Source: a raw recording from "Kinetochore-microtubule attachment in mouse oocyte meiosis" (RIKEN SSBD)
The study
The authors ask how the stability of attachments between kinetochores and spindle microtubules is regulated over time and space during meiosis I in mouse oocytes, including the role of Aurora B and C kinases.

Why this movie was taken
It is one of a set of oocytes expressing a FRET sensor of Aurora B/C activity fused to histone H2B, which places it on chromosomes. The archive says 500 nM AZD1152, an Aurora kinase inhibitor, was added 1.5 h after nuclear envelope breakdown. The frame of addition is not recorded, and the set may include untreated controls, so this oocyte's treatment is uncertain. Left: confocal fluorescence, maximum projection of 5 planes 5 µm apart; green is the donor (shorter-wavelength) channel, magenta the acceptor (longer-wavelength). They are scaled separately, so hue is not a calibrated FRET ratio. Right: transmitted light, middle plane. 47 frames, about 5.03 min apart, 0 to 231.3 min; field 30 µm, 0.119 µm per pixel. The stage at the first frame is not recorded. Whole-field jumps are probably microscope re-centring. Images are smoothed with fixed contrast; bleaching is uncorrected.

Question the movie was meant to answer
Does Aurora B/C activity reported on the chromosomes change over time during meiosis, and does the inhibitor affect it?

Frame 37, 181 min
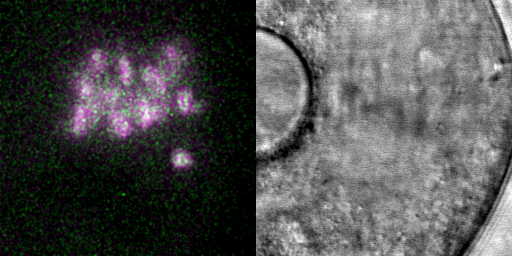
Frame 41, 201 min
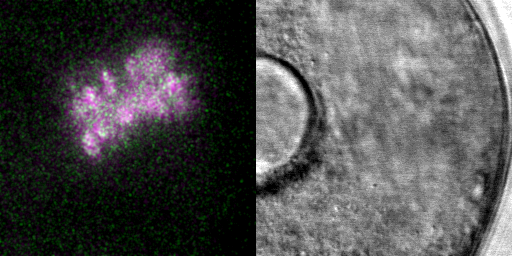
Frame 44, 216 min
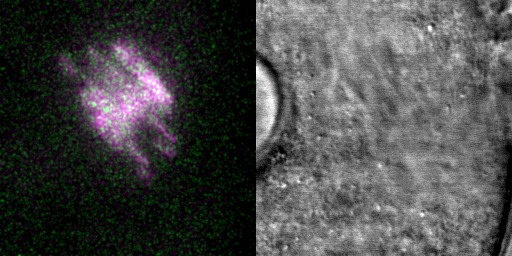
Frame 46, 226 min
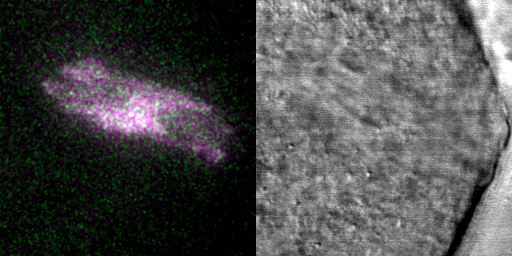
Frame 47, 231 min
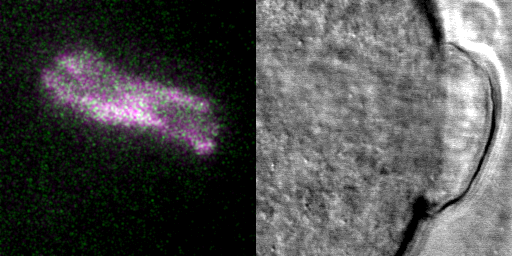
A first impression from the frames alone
Cortical outgrowth begins while chromatin is continuous from end to end. Seen: a loose band at 201 min is drawn out from 211 min, exceeds 20 µm by 221 min, and by 231 min a wide cortical dome encloses one end, with no gap between two chromatin sets. Known: homologs normally part into two masses in anaphase I before the polar body forms, and loss of both Aurora B and C activities is reported to override the checkpoint. Inference: the cell-cycle and cortical programmes ran ahead of homolog resolution. A second oocyte in the set with little ratio change also extrudes over unseparated chromatin, so low sensor phosphorylation may not be the cause; phototoxicity or sensor load on chromatin could be shared causes.

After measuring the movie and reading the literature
Polar body bulges while stretched chromosomes remain joined
In one mouse egg cell whose sensor suggests it received an Aurora inhibitor, the cell surface starts to bulge out a polar body over chromosomes drawn into one long continuous strip, which had not parted into two groups when filming stopped about 15 minutes later.

What cannot be tested comes first. No cyclin, securin, tubulin or kinetochore label exists, this oocyte's treatment is not recorded, no oocyte in the set shows a normal anaphase I, and filming stops about 15 min after anaphase begins. Cause is therefore inference; shape and timing are seen.

Seen in 1 of 4 oocytes, L15: the metaphase band becomes a strip along the spindle between 216 and 231 min, about 22 µm long by 226 min. It has no clear gap (valley index 0.99-1.00), although lighter smoothing leaves a shallow dip at 231 min (0.93; donor 0.87). The movie is a maximum projection, so overlap was modelled: two sets spanning 22 µm leave a valley of 0.34 or lower at any tilt to 60 degrees, even with half the chromatin lagging. A bulge appears at 226 min and a dome at 231 min, with the outer chromatin end inside it. Projection cannot distinguish one linked body from chromosomes stretched side by side.

The interpretation is half right. Published 5-min imaging found protrusion starting in the first 12 min of a 25-min anaphase I in 20 of 20 oocytes. L15 bulges 5-10 min after visible onset, so its cortex did not run ahead. The unusual part is chromatin whose middle is still densest at 22 µm.

L21 repeats this only partly. Its dome is present by 206-211 min and no two sets have formed 20-25 min later, but from 206 to 221 min small clusters lie apart from the central mass; it is one piece only in the last two frames. So 2 of 2 oocytes that reach anaphase extrude over unparted chromatin. L4 and L8 never reach it and neither support nor oppose.

L15 was probably treated: its donor falls while its acceptor rises over 50 min. Under the archive's schedule, anaphase came at about 4.9 h, earlier than published extrusion at 7-9 h. L21's rise is small, its treatment unknown; sensor load and light damage stay open.

The favoured reading (about 50%) is a faulty anaphase after Aurora B/C loss. Its parts have precedent: blocking both kinases disables the checkpoint and gives polar bodies that start and retract, likened to AZD1152 and ZM447439 treatment, and Cdk1-inhibited oocytes protrude over unsegregated chromosomes. A slow anaphase cut off by the end of filming remains plausible (about 25%).

The source paper was unavailable beyond its abstract, which does not mention this. What is left as new is a finer view in one oocyte.

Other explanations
1) Slow or lagging anaphase I, with parting to follow (about 25%). For: normal anaphase lasts 25.4 min and protrusion began in its first 12 min in 20 of 20 oocytes, so bulging before full parting is normal; a shallow dip may be appearing at frame 47. Against: at 22 µm the middle is still the densest part; L21 has not parted 20-25 min after its dome. 2) Uncleaved cohesin or entangled DNA from phototoxicity or sensor load on histones (about 20%). For: all oocytes are injected and imaged every 5 min; both that reach anaphase fail to part. Nothing here tests it: L4 and L8 never reach anaphase. 3) Two separated sets overlapping in projection (under 5%): contradicted by the tilt model, though sections are not available. 4) Bleb unrelated to anaphase (under 3%): it forms at the outer spindle end just after elongation.

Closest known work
Nearest: PMC3937256 (opened, passages read). AURKC-DN, which blocks Aurora B and C, gives oocytes that begin extruding, fail cytokinesis and retract (about 95%), called reminiscent of ZM447439 and AZD1152, with H2B-mCherry movies at 20 min steps. Same: perturbation and attempted extrusion. Differs: the passages read do not describe a continuous strip at 5 min steps; figures not viewed. PMC6168559 (opened): protrusion starts in early anaphase, and Cdk1 inhibition gives protrusion with unsegregated chromosomes trapped in the furrow. Same: outgrowth independent of segregation. Differs: Cdk1 inhibitor, not Aurora. PMC4534787 (opened): review of premature segregation and cytokinesis failure after Aurora B/C loss. PMC4542505 (opened): shared checkpoint and cytokinesis roles; unresolved chiasmata with AURKB overexpression. PMC8102010 (opened): extrusion then retraction after checkpoint bypass with reversine. Yang 2010, cited in these, was not opened. Left as new: only the 5-min view of a 22 µm unparted strip at outgrowth, in one oocyte.

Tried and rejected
Projection: the movie is a maximum projection of 5 planes 5 µm apart, which can hide a gap between sets at different depths; a two-disc model spanning 22 µm at tilts 0-60 degrees always left a deep valley. It cannot show whether the strip is one linked body or many stretched chromosomes lying side by side. Maximum projection also makes intensity fractions non-quantitative. Display clipping: small; my first report said none, which was wrong. Bleaching as the sensor change: rejected, acceptor rises as donor falls. Defocus: L8 frames 41, 44, 45 are blurred, main 41-47 are not. My earlier statement that L21 is one connected mass throughout is withdrawn, as is the use of L4 and L8 as evidence against phototoxicity. One guessed id for Yang 2010 was unavailable. All ten searches used; no title or abstract returned described this in AZD1152-treated mouse oocytes.

